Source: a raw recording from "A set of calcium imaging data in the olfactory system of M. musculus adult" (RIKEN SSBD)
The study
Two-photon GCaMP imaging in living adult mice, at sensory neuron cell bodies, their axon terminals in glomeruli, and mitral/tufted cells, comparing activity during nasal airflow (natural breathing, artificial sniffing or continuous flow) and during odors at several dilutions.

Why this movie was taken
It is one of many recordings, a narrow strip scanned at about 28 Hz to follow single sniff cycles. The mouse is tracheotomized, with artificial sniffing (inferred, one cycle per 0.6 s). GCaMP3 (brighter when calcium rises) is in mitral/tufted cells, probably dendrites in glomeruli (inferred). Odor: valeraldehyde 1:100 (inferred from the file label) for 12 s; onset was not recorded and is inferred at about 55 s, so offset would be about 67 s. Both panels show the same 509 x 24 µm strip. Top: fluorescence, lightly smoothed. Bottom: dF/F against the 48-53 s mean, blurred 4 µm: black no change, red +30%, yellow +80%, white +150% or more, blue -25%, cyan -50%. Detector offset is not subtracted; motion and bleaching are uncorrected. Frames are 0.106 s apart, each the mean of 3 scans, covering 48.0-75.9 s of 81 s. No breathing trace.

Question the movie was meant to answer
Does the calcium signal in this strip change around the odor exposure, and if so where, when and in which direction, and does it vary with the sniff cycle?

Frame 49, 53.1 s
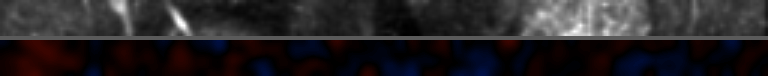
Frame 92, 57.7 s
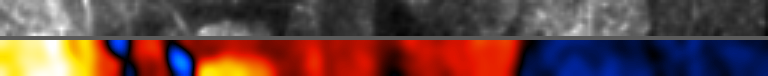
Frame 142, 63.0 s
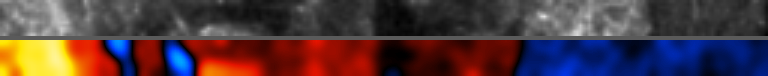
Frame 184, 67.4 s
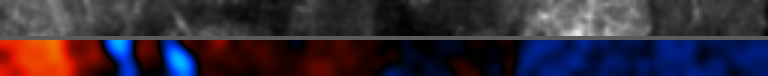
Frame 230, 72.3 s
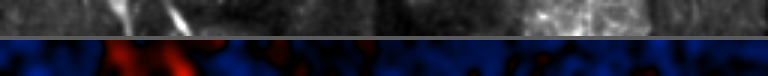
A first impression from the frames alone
Odor advances the tuft's sniff-locked calcium peak by about 0.1 s at once, although its suppression builds over seconds. The notes measured peaks about 0.1 s earlier in the 0.60 s cycle from odor arrival, largely returning afterward, in all four trials. The mean falls more slowly: the tuft is near baseline at 56.0 s and deepest near 59-60 s. The timing change and the loss of mean calcium therefore have different kinetics and may have different causes. Candidates are earlier sensory input or fast inhibition cutting each response short for timing, and slower inhibition or weaker input for the mean. A timing code carried by a glomerulus that looks merely 'suppressed' would be missed by trial-averaged dF/F.

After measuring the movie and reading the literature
Odor shifts pulse timing in a dimming glomerulus
In all four odor trials of one field of view, a bright glomerulus in the mouse olfactory bulb began its sniff-by-sniff calcium pulse about 0.09 s earlier within one sniff and held that timing for the 12 s of odor, while its average brightness sank over several seconds.

What cannot be tested comes first: there is no airflow trace, blank valve, sensory-terminal recording or dilution series, and all four trials show one field and one odor. Cause is therefore inferred.

Mitral and tufted dendrites in some glomeruli pulse with each sniff without odor. One bright tuft does so at about 16% of its mean. With odor, its pulse comes 90-98 ms earlier in 4 of 4 trials, against pre-odor wander of at most 10 ms. The cycle stays at 0.600 s, the dF/F panel agrees, and simulated 3-scan averaging adds no bias. The rising edge moves within one sniff; the falling edge needs two to four. The mean falls 5-9% by 0.6 s and 19-23% by 2.4 s, slower in 4 of 4 than a step seen through the 0.5-0.6 s calcium decay in this strip. The kinetics therefore differ, as the first reader said. Two separate causes are not shown.

Light from neighbours is not the source: subtracting it enlarges the shift. Nor does every place move equally: the right-hand region advances 11-27 ms and the mid region 53-58 ms. But the advance is not the tuft's alone. A bright structure near the left, which also dims, advances 90-99 ms in 4 of 4. A valve-linked flow change is thus unlikely, not excluded.

Of the first reader's candidates, inhibition that cuts each response short fails as the main account, because the rise moves and the pulse does not narrow. Earlier input fits better. The tuft's first departure from rhythm is upward in 4 of 4, beyond every pseudo-onset. Whether it precedes other excited regions depends on the threshold, and by 5% of baseline it does not in 3 of 4, so I do not claim it. Earlier or released inhibition remains open.

After odor, timing drifts back over 3-4 s in 4 of 4, while modulation depth is 0.92-0.99 by 67.6-69.1 s. Residual odor is a natural but unmeasured reason.

The main result is probably what the data were collected to show. The likely source, Iwata et al. 2017, could not be opened; PMC12506969 describes it as odors shifting the phase of airflow-driven oscillations. The nearest result I opened, PMC7378796, reports mitral spikes about 62 ms earlier during excitatory responses. What I did not find in print is the combination in a dimming glomerulus: a rising edge that moves in one sniff, a mean that falls over seconds, and timing that returns slowly.

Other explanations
1. Inhibition clipping each response with the rise unmoved: against, because the rise advances 88-96 ms and width is unchanged, 4 of 4. In the first cycles the fall advances only half as much as the rise, opposite to clipping. About 5% as main cause of timing.
2. Earlier timing, or release, of inhibition without earlier excitation: not testable here, about 25%.
3. Airflow or sniff timing changed by the valve. For it: several places advance (tuft 90-98, structure at 112-130 90-99, mid 53-58 ms, and right-hand region 11-27 ms over 57.5-66.6 s). Against: unequal sizes in one strip, period unchanged, recovery over 3-4 s. Regions driven by different phases of a changed flow could still differ. No blank: about 12%.
4. Scattered light from excited neighbours: shift is -80 to -102 ms at columns 516-643, subtracting 0.1-0.8 of mid or left makes it larger, and mixing with mid needs 4.4-5.5 times its signal and a 32-42% higher mean, while the mean fell 20-24%. Light does affect the border: columns 500-515 give -56 to -68 ms. About 2%.
5. Averaging, sampling or display: 3-scan averaging of simulated pulses recovers 0, 50 and 95 ms within 0.3 ms mean, SD 2 ms, even with falling mean and amplitude; saturation, drift and clock slip excluded. About 1%.

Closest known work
Nearest opened: PMC7378796 (section read): in anesthetized mice putative mitral cell spikes peak at 207 instead of 269 ms after inhalation during excitatory odor responses (n = 21 cell-odor pairs). Same direction, similar size; differs because those cells are excited, here the mean falls.
PMC12506969 (passages): secondhand statement of the core result, odor-induced phase shifts of airflow-locked oscillations (Iwata 2017, not opened).
PMC8059884 (passages): suppressed M/T calcium nearly always comes with reduced glutamate; favours changed input. No phase advance in a suppressed glomerulus in the passages read.
PMC12236928 (passages): earlier-activated glomeruli suppress M/T cells of later ones after about 30 ms for >180 ms; relevant to loss of later drive.
PMC3610170 (passages): sniff-dependent M/T dynamics, not this shift. PMC7335155 (abstract only): odor antagonism in sensory neurons, a possible cause of reduced input.
Left as possibly new: rising-edge advance within one sniff while the mean falls over seconds, and the slow phase return after odor, in one glomerulus.

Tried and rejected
Rejected as causes of the shift: neighbour light, period drift, image drift, saturation and duplicates, 3-scan averaging, colour mapping.
My own claims withdrawn on re-test: 'the tuft is among the first excited' (threshold-dependent); 'the shift belongs to the tuft' (a dimming structure at 112-130 shares it); 'indicator integration explains much of the slow mean' (a 0.5-0.6 s filter is too fast); 'amplitude returns at once' (weak in trial 22).
Unusable: left tuft and columns 290-370 have too little pre-odor rhythm; structure at 172-188 gives -116 to -129 ms in 3 trials at 0.2-0.3 of its amplitude and is uninterpretable in trial 22 (0.08 of amplitude). Raw 28 Hz data not available.

